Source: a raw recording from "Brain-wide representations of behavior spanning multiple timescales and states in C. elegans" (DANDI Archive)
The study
The authors record neurons across the head of freely crawling adult C. elegans while measuring locomotion and feeding with a separate camera. They ask how neurons represent behaviour, over which timescales, and how this depends on the animal's state.

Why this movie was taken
It is one of 38 worms in the collection, some given one brief heat pulse halfway through about 16 min. This is a young adult of NeuroPAL strain SWF702. The excerpt is 100 volumes (775-874 of 1615), one per 0.6 s, 0 to 59.58 s. An infrared laser warms the worm by about 10 °C for 1 s at about 16 s (gone within 3 s). Left: nuclear GCaMP (brighter with calcium) as recorded. Top right: the same, centred and rotated to hold the head roughly still. Bottom right: calcium-insensitive red nuclear markers, aligned alike; changes seen in both right panels are motion or focus. Spinning-disk maximum projections over depth, lightly smoothed, fixed contrast; 0.36 µm per pixel. Depth is lost, fast movement smears nuclei, alignment is only rigid, bleaching is uncorrected, neurons are not identified, and the view may be rotated or mirrored. The excerpt was not chosen for what it shows.

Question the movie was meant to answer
Does GCaMP signal in head nuclei change over this minute, including around the heat pulse, where and when, and can it be separated from head movement?

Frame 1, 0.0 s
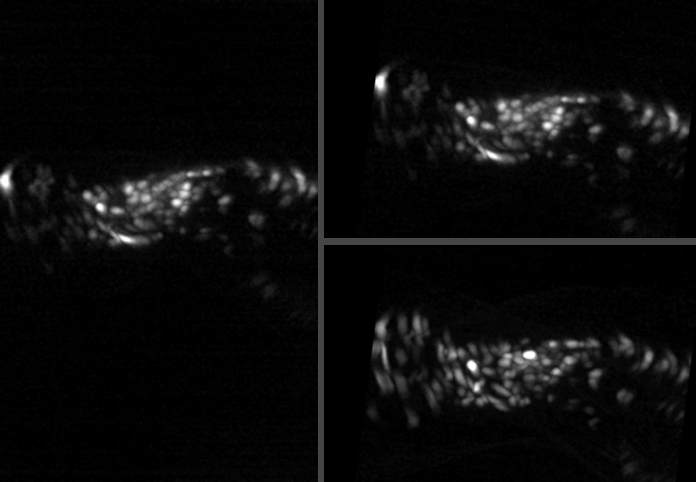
The system is the brain of a crawling adult worm: densely packed ganglia around the pharynx, whose neurons exchange signals largely in the nerve ring, a bundle of neurites that this nuclear label leaves dark. When a neuron depolarises, calcium enters and spreads to the nucleus, where GCaMP reports it, smoothed and slightly delayed. In other work, sensory neurons feed interneurons that set forward or reverse crawling, while motor neurons drive head bending and feeding. The experiment will soon warm the worm abruptly. Known heat responses begin in thermosensory and nociceptive neurons such as AFD and FLP and typically lead to reversal; the same study also asks whether the network's state changes for longer.

At this moment the worm is unheated and its neurons differ widely in GCaMP level. Several nuclei in the central ganglia and a crescent at one end of the head stand out, whereas many nuclei around that end are dim in GCaMP yet clear in the red marker, so they are in focus but probably low in calcium or reporter. The thinning row leading away from the ganglia is probably the start of the ventral cord. Elongated nuclei, some elongated in both channels, suggest movement or crowding. One frame sets a baseline; it cannot show which bright neurons are active.

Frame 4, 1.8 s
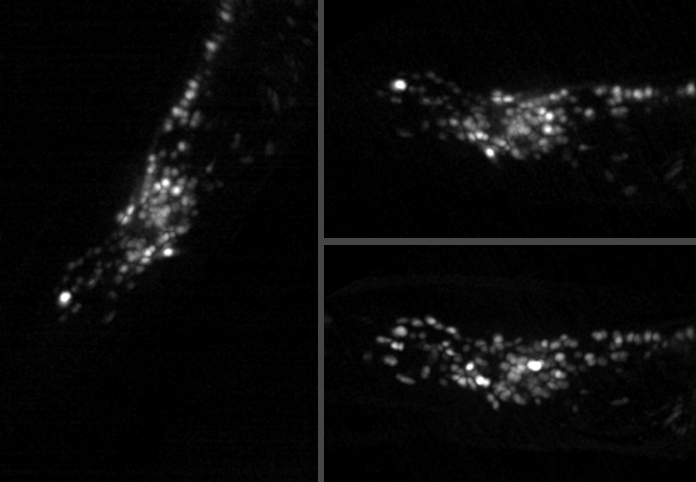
The worm is crawling forward, at about 0.13 mm/s by the behaviour record, and makes a large, fast head and neck movement before any heat. Its head swings by some 80 degrees in 1.2 s. The bend behind the ganglia curves away from the presumed ventral cord, probably dorsally, and has mostly straightened by 1.8 s, while the front of the head tips toward the cord side. Alternating contraction of dorsal and ventral muscles, driven by head and cord motor neurons, would produce this.

As movement slows, nuclei become round in both channels. The crescent described earlier resolves into a single nucleus in the foremost cluster, and the bright arc opposite the cord likewise shrinks to a compact nucleus, so both shapes came mainly from motion smear. The faint body outline continues, still wide, ahead of this cluster, so it is not the nose tip; these are probably neurons of the pharynx's front bulb, where cells such as NSM lie (PMC2375884). This anterior neuron stays very bright in GCaMP and has a clear, ordinary red counterpart, suggesting sustained calcium or high reporter expression. No clear calcium transient can be assigned yet.

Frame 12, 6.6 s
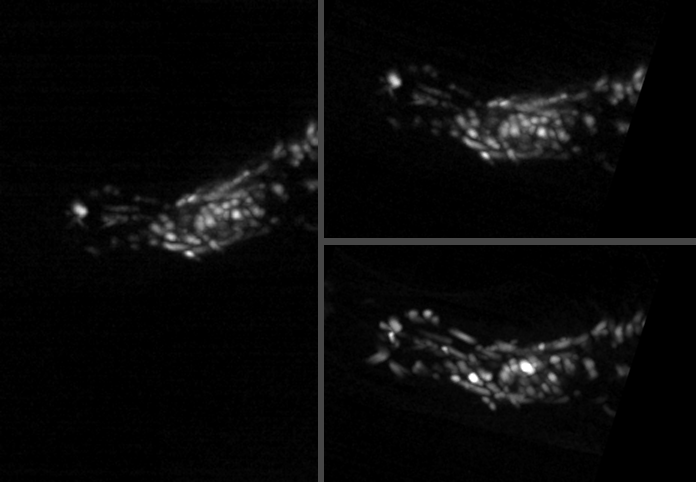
The worm keeps swinging its head from side to side while crawling forward at about 0.11 mm/s, still before the heat. Its head axis turns one way by 3.0 to 3.6 s, back by 4.8 s and over again by 6.0 s, a cycle of roughly 3 s. The neck bends away from the presumed ventral cord at 3.6 to 4.2 s, then straightens and bends toward it by 6.6 s. This is what alternating dorsal and ventral muscle contraction would produce, probably driven by head and neck motor neurons with stretch feedback.

Front nuclei smear crosswise at 2.4 s, as in a fast lateral sweep, but many smear lengthwise at 6.6 s, so the head is also shifting along its axis. The anterior neuron and the neuron opposite the cord stay bright in GCaMP through the swings up to 5.4 s, arguing against strong modulation with each bend. Both then weaken, by roughly a quarter at 6.6 s. The anterior neuron is already weaker at 6.0 s, when it is compact and its red counterpart is unchanged, so its calcium is probably starting to fall; for the other, smear at 6.6 s leaves this less sure.

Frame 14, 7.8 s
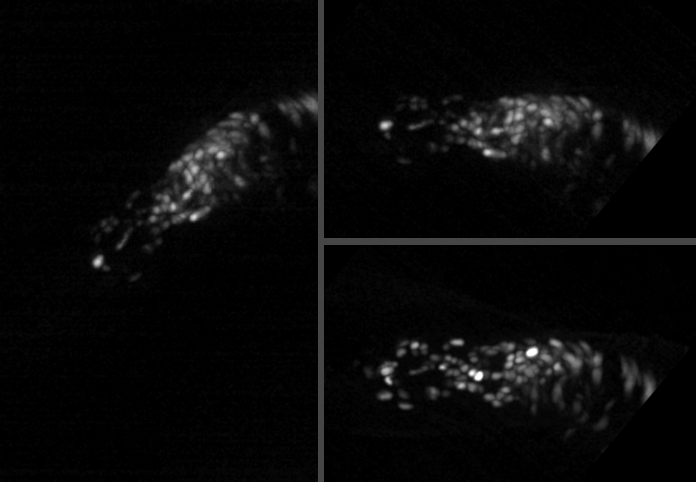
The worm now changes direction: the behaviour record puts the start of a reversal at about 7.3 s, before any heat. In the head this coincides with a rapid exchange of neck bends. At 6.6 s the neck curves toward the presumed ventral cord; by 7.2 s the cord-side row of nuclei arches along the outside of the bend, and by 7.8 s the neck curves strongly away. Relaxation of muscle on the cord side with contraction opposite would produce this, probably through cross-inhibition between opposing motor circuits. By 7.8 s the front nuclei are compact while those at the rear smear crosswise, so the neck is still sweeping after the front of the head has slowed.

Two landmark nuclei in the red marker shift toward the cord side, suggesting the head also rolls slightly or deforms, so rearrangement of GCaMP around them is not evidence of new activity. The anterior neuron is compact again at 7.2 s yet about a third dimmer than at the start, with its red counterpart unchanged. The neuron opposite the cord has lost about as much. Smear therefore does not explain the dip; calcium is probably falling in both around the switch from forward crawling to backing.

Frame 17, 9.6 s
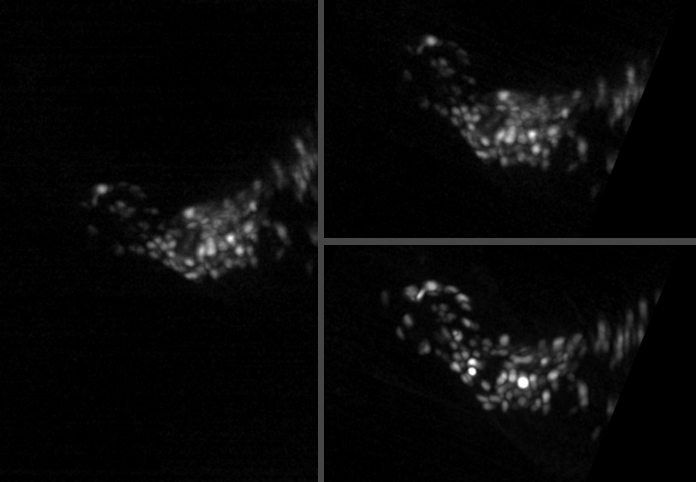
The backing worm swings its head into a deep bend toward the presumed ventral cord, opposite to the neck bend at 7.8 s and still before the heat. The front of the head has tipped cordward by 9.0 s; by 9.6 s it is folded over and the neck curves sharply the same way, its nuclei still streaked while most of those ahead are compact. During reversal the body wave should run toward the head, so a bend appearing first at the front probably reflects separate control of the head muscles rather than that wave.

The brightest red landmark moves from near the cord-side edge toward mid-head, so the ganglia again roll or deform. The anterior neuron has fallen to less than half its starting GCaMP, and the neuron opposite the cord to about half, while red at both is little changed. This is a steady decline over about four seconds and through both bend directions, so falling calcium tied to the change in crawling direction fits better than coupling to each bend. A cord-side nucleus at the front of the ganglia looks brighter at 9.6 s, but that is still tentative.

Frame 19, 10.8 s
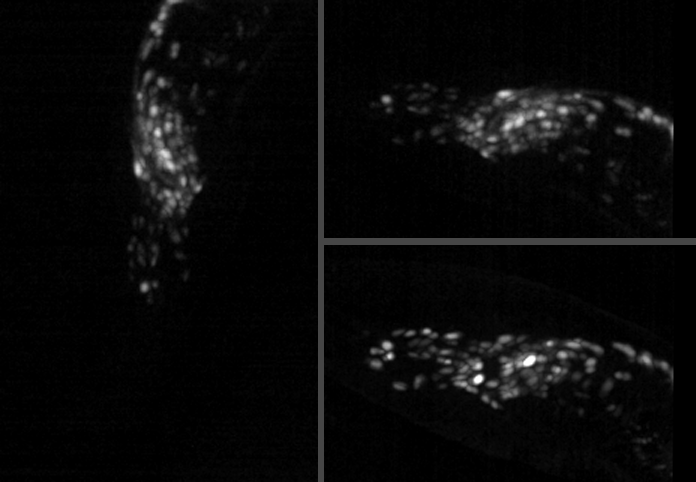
The worm, still backing, swaps its cordward bend for one in the opposite direction within 1.2 s, before the heat. Here the neck leads: by 10.2 s it has straightened, its nuclei still streaked, while the front of the head remains folded cordward; by 10.8 s the front has straightened and the presumed ventral cord row arches along the outside of the bend. Cord-side muscle probably relaxes as opposing muscle contracts. A bend that changes first in the neck and then in the head is what a wave travelling noseward would give during the recorded reversal, although independent head muscle control could contribute.

The brightest red landmark returns toward the cord edge, as at 7.8 s, so the ganglia's roll or deformation may recur with bending. The cord-side GCaMP nucleus suspected of brightening at 9.6 s persists and strengthens, arguing against a change tied only to that posture; its calcium is probably rising. The anterior neuron and the neuron opposite the cord keep fading, each to about 40 per cent of its starting GCaMP, while red at both is unchanged. Their decline has therefore outlasted a full exchange of bends.

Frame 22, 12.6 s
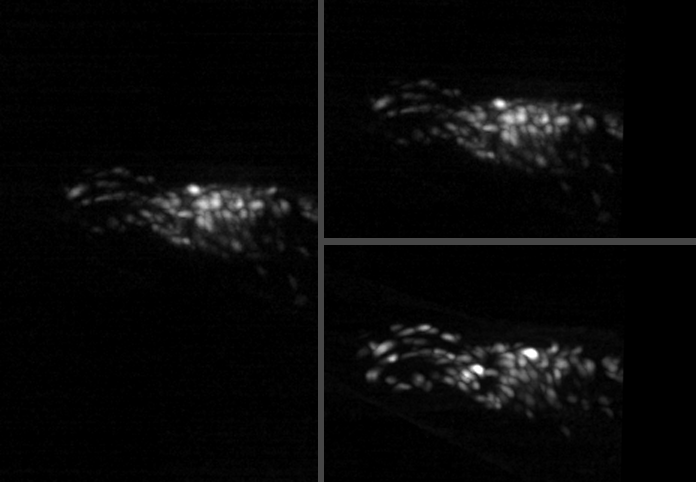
The reversing worm unwinds its neck bend and swings its head by roughly a right angle toward the presumed ventral cord in 1.8 s, still before the heat. At 11.4 s the neck nuclei smear crosswise in both channels, so the neck is sweeping fast. By 12.0 s most nuclei are compact and the bend is shallower; by 12.6 s the visible neck is nearly straight, while front nuclei streak lengthwise along curved paths. Opposing muscle probably relaxes as cord-side muscle contracts.

The brightest red landmark lies near the cord edge at 11.4 to 12.6 s even as the neck straightens, so neck bending alone does not set the ganglia's roll or deformation.

The cord-side neuron at the front of the ganglia now stands out in GCaMP, about twice as bright as just after the reversal began, without a matching bright red nucleus. It rises through several bends in both directions, so increasing calcium during backing is the likelier reading; crowding may add to it. Interneurons such as AVA, AIB and RIM are active during reversals in other work (PMC8570696), but this cell is not identified. The anterior neuron is down to about 30 per cent of its starting GCaMP, with red unchanged.

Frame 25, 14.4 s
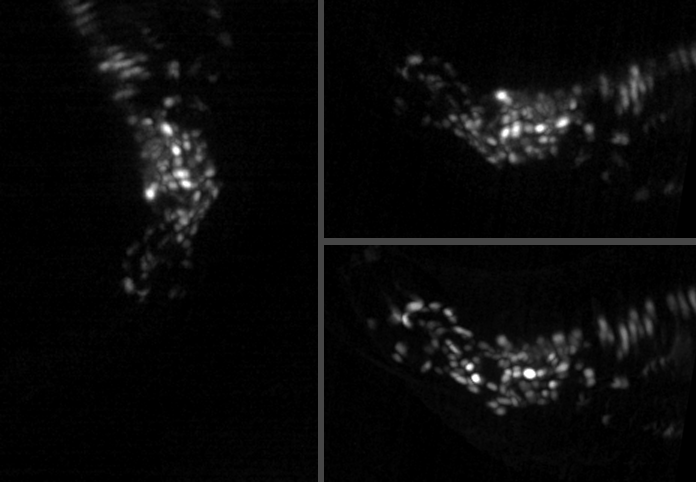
The backing worm draws its head and neck into a deep C-shaped bend, concave toward the presumed ventral cord, still before the heat. The front of the head tips cordward by 13.2 s; by 13.8 s the neck is strongly curved the same way, its nuclei streaked. Yet by 14.4 s the head as a whole has turned by somewhat more than a right angle away from the cord side. A head that takes up the heading its neck already had is expected of a worm backing along a curved track, which fits the recorded reversal; cord-side muscle of head and neck is probably contracting together.

The brightest red landmark and a row of GCaMP-bright mid-ganglia nuclei both shift toward mid-head, so tissue roll or deformation helps separate that row. Yet its nuclei look brighter at 13.8 s despite motion, and remain so at 14.4 s, so calcium is probably rising there too, as in the cord-side front neuron, which stays bright. The anterior neuron is faint, at about a quarter of its starting GCaMP, in a neighbourhood that stays clear in red. It had already faded before this bend, which argues against bend-linked calcium.

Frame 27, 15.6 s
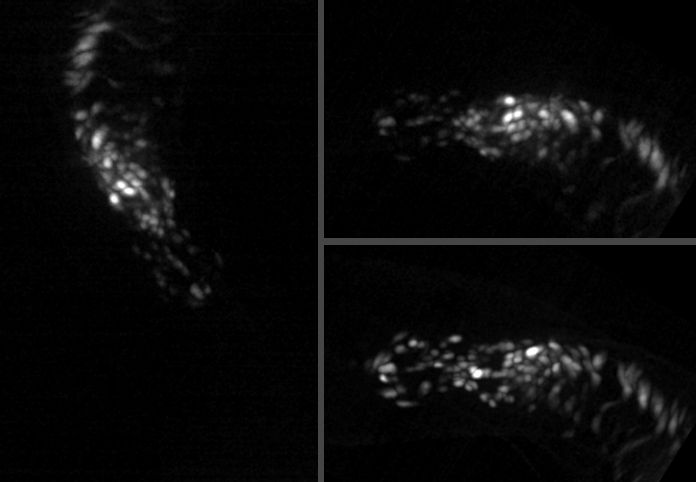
The worm unwinds its cordward C-bend and throws its neck into the opposite bend within 1.2 s, probably as cord-side muscle relaxes and opposing muscle contracts. The neck again leads: at 15.0 s the presumed cord row is nearly straight while the front of the head still tips cordward. By 15.6 s the front is straight and the streaked row arches along the outside of the bend. This repeats the sequence at 9.6 to 10.8 s: both cordward bends appeared first at the front of the head but unwound from the neck. The unwinding fits a noseward wave in the recorded reversal; the front-first start probably needs separate control of the head muscles.

The brightest red landmark returns cordward, and the GCaMP-bright mid-ganglia nuclei shift with it. The front ones stay bright, so they are not tied to the cordward posture, while apparent dimming farther back coincides with smear. The anterior neuron stays low, at about a quarter of its starting GCaMP, despite the straight head. Heat is due at about 16 s, so the last pre-heat baseline is a worm about 8 s into a reversal, with some ganglion neurons already bright and others already faded.

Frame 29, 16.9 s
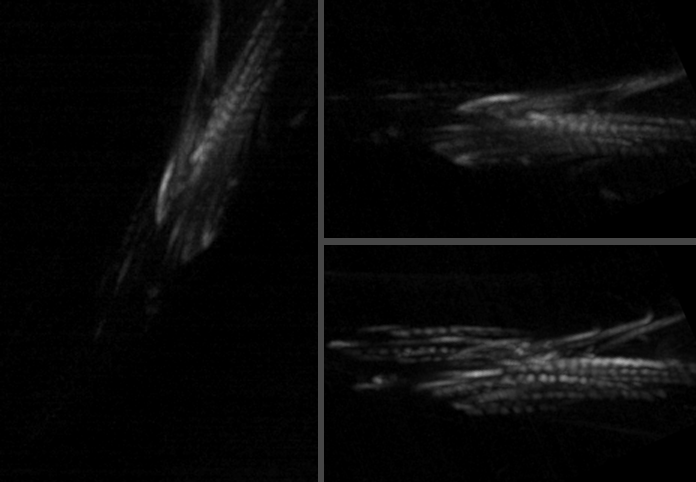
The worm, already about 8 s into a reversal, suddenly lunges along its own long axis as the heat pulse is due, consistent with a heat-evoked escape laid over the backing in progress. The heat did not start this reversal, and the three-second mean speed stays near 0.10 mm/s backward. At 16.2 s many nuclei are compact but others in the same volume are already streaked, so movement probably began or accelerated while that volume was being scanned. The neck is also less bent. By 16.9 s almost every nucleus has become a long lengthwise trail in both channels, often beaded where one nucleus was probably caught at successive depths. Known heat circuits act through AFD and FLP (PMC3308950), but the trails themselves do not reveal direction.

At 16.2 s GCaMP relative to red falls by about a fifth to a third across the whole head at once, in compact as well as streaked nuclei. A drop shared by so many cells is more likely dimming of GCaMP by warmth than a calcium fall. At 16.9 s smear spreads the light, so no single-neuron change can be read. One bright GCaMP trail at the cord edge may be the front neuron.

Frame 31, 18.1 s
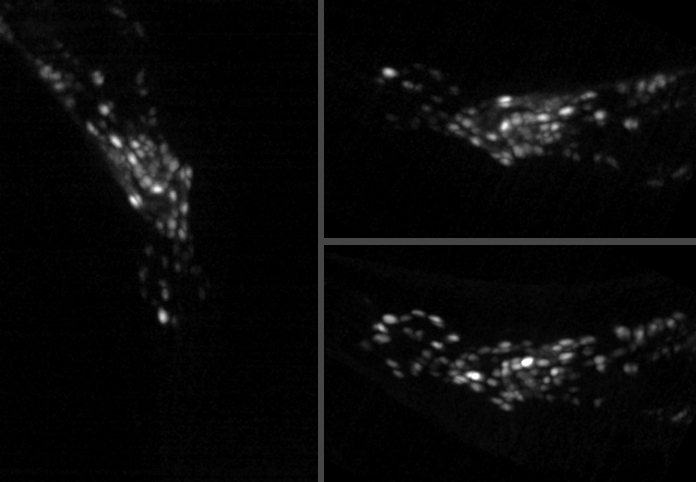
The worm's lengthwise lunge has given way to a shallow bend toward the presumed ventral cord, and by the behaviour record it is still backing. At 17.5 s the ganglion nuclei are compact while neck nuclei still smear crosswise, so the neck is sweeping sideways; by 18.1 s it is mostly resolved. Cord-side muscle is probably contracting.

The ganglia are back to their earlier GCaMP by 17.5 s, so the head-wide dimming lasted about a second, which favours warming or motion over a lasting calcium fall. Against that background the anterior neuron is now conspicuous. It had sat at about a quarter of its starting GCaMP for several seconds before the pulse; by 18.1 s it is roughly 2.5 times brighter than that, while its red counterpart is unchanged. Focus should have changed both channels, so a calcium rise at the time of the heat is likely. Its probable place in the pharynx makes a feeding-related role conceivable, but it is unidentified, and the lunge is an alternative trigger to warmth. The front cord-side neuron stays bright, much as before heat. No widespread new activation is clear.

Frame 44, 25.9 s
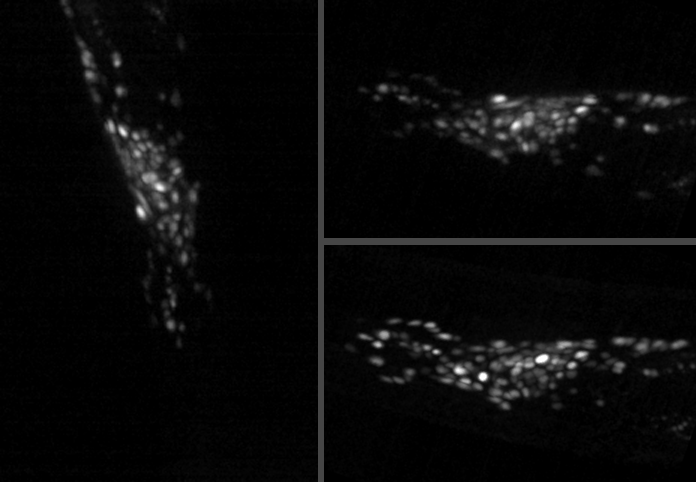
The worm's head becomes much quieter after the heat pulse, and this outlasts the warming, which should be gone by about 19 s. Its neck eases from the cordward bend to a shallow opposite bend by 20.5 to 21.7 s, then straightens. By the behaviour record, backing slows and ends at about 22.3 s, slow forward crawling (0.03 to 0.04 mm/s) follows, and pharyngeal pumping, about 1.5 to 2 per second before, is absent from 18 s. In other work, tyramine from RIM suppresses head swings during reversals (PMC8570696). That fits poorly as the whole cause, since this worm swung its head vigorously while backing before heat and stays quiet once crawling forward.

Just ahead of the nerve ring a neuron brightens in GCaMP from about 18 s, peaks near 21 s and fades by 25 to 26 s, without a parallel red change; its timing makes it a good candidate for a heat-related transient. The anterior neuron fades again, reaching its low pre-heat level by about 23 s. The front cord-side neuron holds until about 23.5 s, then dims by about a fifth, and the rear mid-ganglia neuron weakens too, both after the reversal has ended.

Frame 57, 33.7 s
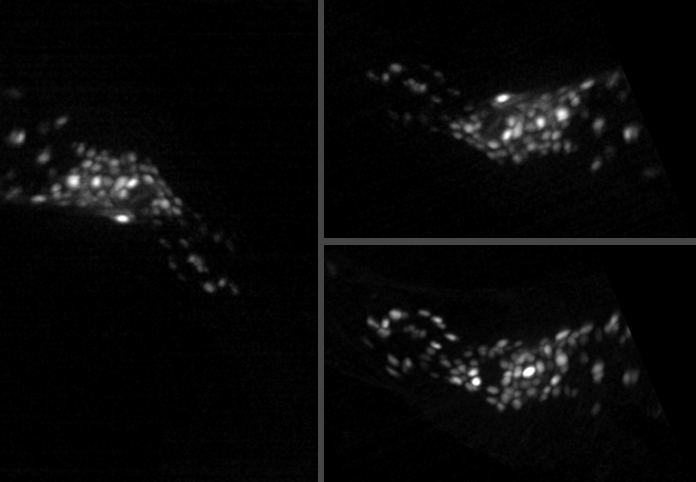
The worm resumes large head and neck swings about 12 s after the heat pulse, as it starts to back again: the behaviour record puts a new reversal from 28.9 s, at about 0.12 mm/s. The neck stays nearly straight through 28.3 s, then bends toward the presumed ventral cord at 30.1 s, its nuclei streaking crosswise. It straightens by 32.5 s before the head turns sharply and the neck bends cordward again by 33.7 s. The quiet phase thus belongs to the slow crawling between reversals as much as to the time since heat.

The front cord-side neuron keeps dimming in GCaMP to 28.9 to 29.5 s, when it is little over half its level at 22 s, then nearly doubles by 34 s while its red signal changes little. The rear mid-ganglia neuron likewise fades before the reversal and grows through it, and by 33.7 s the whole row stands out. The brightest red landmark shifts toward mid-head at 33.7 s, so roll may help expose the row, but a rise spread over several seconds and postures points to calcium that follows backing. The anterior neuron stays low with nearby red nuclei clear.

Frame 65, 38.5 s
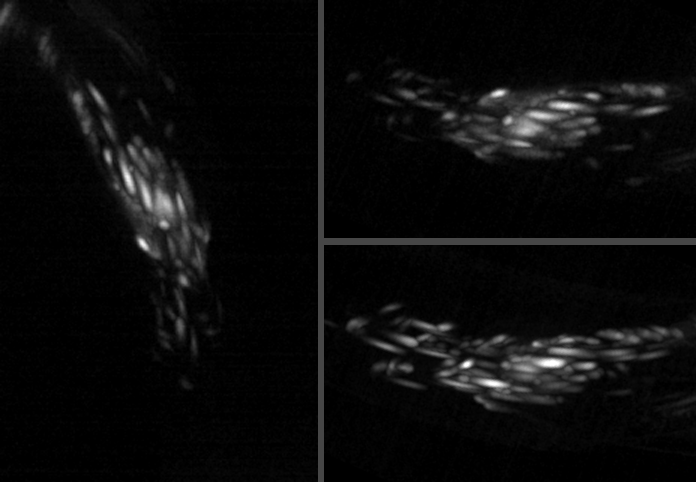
The worm completes another bend cycle, ends its reversal, nearly pauses, then abruptly moves along its own axis. The neck swings from cordward to the opposite bend by 35.5 s, its nuclei streaked crosswise, and straightens by 36.1 s. It then holds a shallow cordward bend with compact nuclei through 37.9 s, before nearly all nuclei streak lengthwise in both channels at 38.5 s. The behaviour record ends the reversal at 37.3 s, so this lunge is more likely a forward surge than another reversal, though the streaks do not show direction. Coming some 20 s after the warming ended, it shows that lengthwise lunges alone do not identify a heat response.

The mid-ganglia row, including the rear neuron, stays bright in GCaMP through the opposite bend and the pause, even as the brightest red landmark returns cordward. That weakens posture and roll as explanations and makes a sustained calcium rise during backing more likely. The anterior neuron remains dim. The front cord-side neuron weakens by about a fifth by 37.9 s, as the reversal ends. Smear makes the diffuse mid-ganglia brightness at 38.5 s unreadable as activity.

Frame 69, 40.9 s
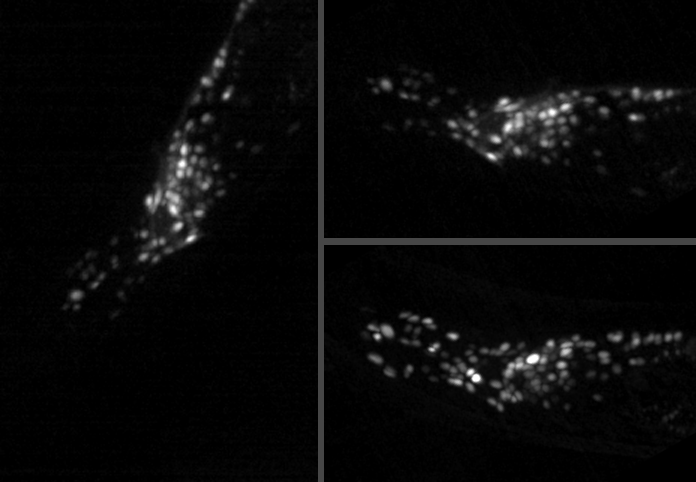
After its brief lunge, the worm crawls forward at about 0.09 mm/s and turns its head steadily toward the presumed ventral cord. Ganglion nuclei are compact by 39.1 s, so the lunge had ended or slowed sharply; the head then swings cordward by roughly 50 degrees through 40.9 s. The head tips cordward, while the aligned neck changes little, so muscle farther back probably helps. In other work, escape reversals are usually followed by a ventral turn (PMC3614513); this gentler turn follows a reversal that ended at 37.3 s, so it may be a mild form of that sequence.

The diffuse mid-ganglia glow at 38.5 s resolves into separate nuclei, confirming smear, and the mid-ganglia row stays bright. The neuron opposite the cord, at the outer corner of the bend, brightens in GCaMP roughly threefold by 40.9 s without similar red brightening. It lies where the bright neuron of the first seconds lay and is probably the same cell. Forward crawling was under way then too, so its calcium may follow that state rather than the bend. The front cord-side neuron dims further. The anterior neuron, whose red counterpart has been clear throughout, brightens by about a third, a small partial recovery.

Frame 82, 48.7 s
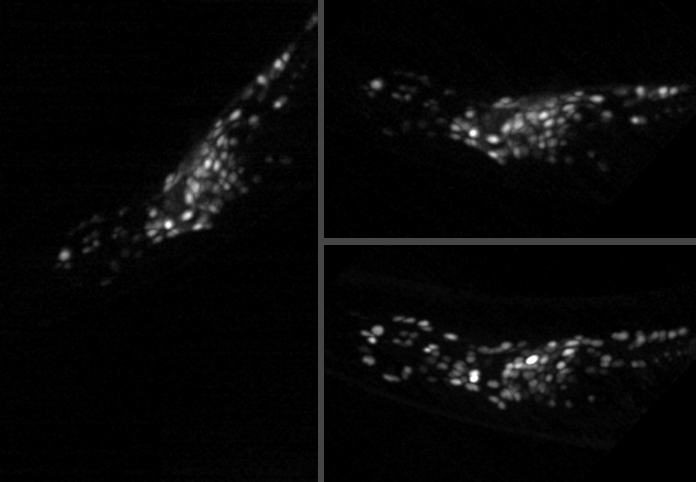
The worm finishes its cordward turn and then holds its head nearly still; the behaviour record gives almost no net movement from 42 to 48 s, so this is a pause. The head and neck turn together by a further 15 degrees or so, mostly by 42 to 43 s, and afterward keep a shallow cordward bend with compact nuclei.

In this stillness, a neuron just ahead of the nerve ring, beside a bright red landmark, brightens in GCaMP from about 43 s, is prominent by 44.5 s and stays so through 48.7 s. The landmark was already bright and barely moves, making this one of the clearest likely calcium rises so far. It lies slightly apart from the neuron that brightened after heat and is probably another cell. As it rises, the neuron at the outer corner fades from about 46 s although the bend persists, so its signal does not simply follow posture. The front cord-side neuron dims by some 40 per cent, supporting a slow calcium fall while the worm is not backing, and the mid-ganglia row weakens. The anterior neuron meanwhile climbs slightly. Opposite changes in nearby cells argue for changing network activity rather than bleaching.

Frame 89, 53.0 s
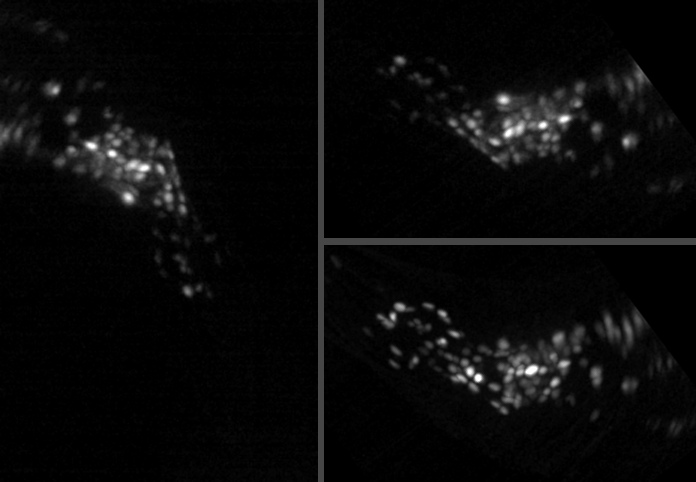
The worm leaves its pause by backing, a reversal the behaviour record starts at about 48.7 s, and several head neurons switch activity with it. The neck bends toward the presumed ventral cord at 49.3 and 50.6 s, nearly straightening after each bend, then bends deeply cordward by 53.0 s as its nuclei streak crosswise. The head's heading nevertheless rotates roughly a right angle away from the cord side, as expected when the worm backs along a curved path and its head takes up the heading the neck already had.

The neuron ahead of the nerve ring starts to fade in GCaMP by 49.3 s, soon after the reversal begins, while its neighbouring red landmark stays bright. The front cord-side neuron brightens from 49.3 to 50.6 s and has doubled by 53.0 s, and the mid-ganglia row strengthens by 51.8 s, both without comparable red gains. This is the third reversal in which they rise, so they probably belong to a backing-related state, although roll may exaggerate the change. The anterior neuron slips back at the same time. The front cord-side neuron's earlier dimming was therefore reversible, not bleaching.

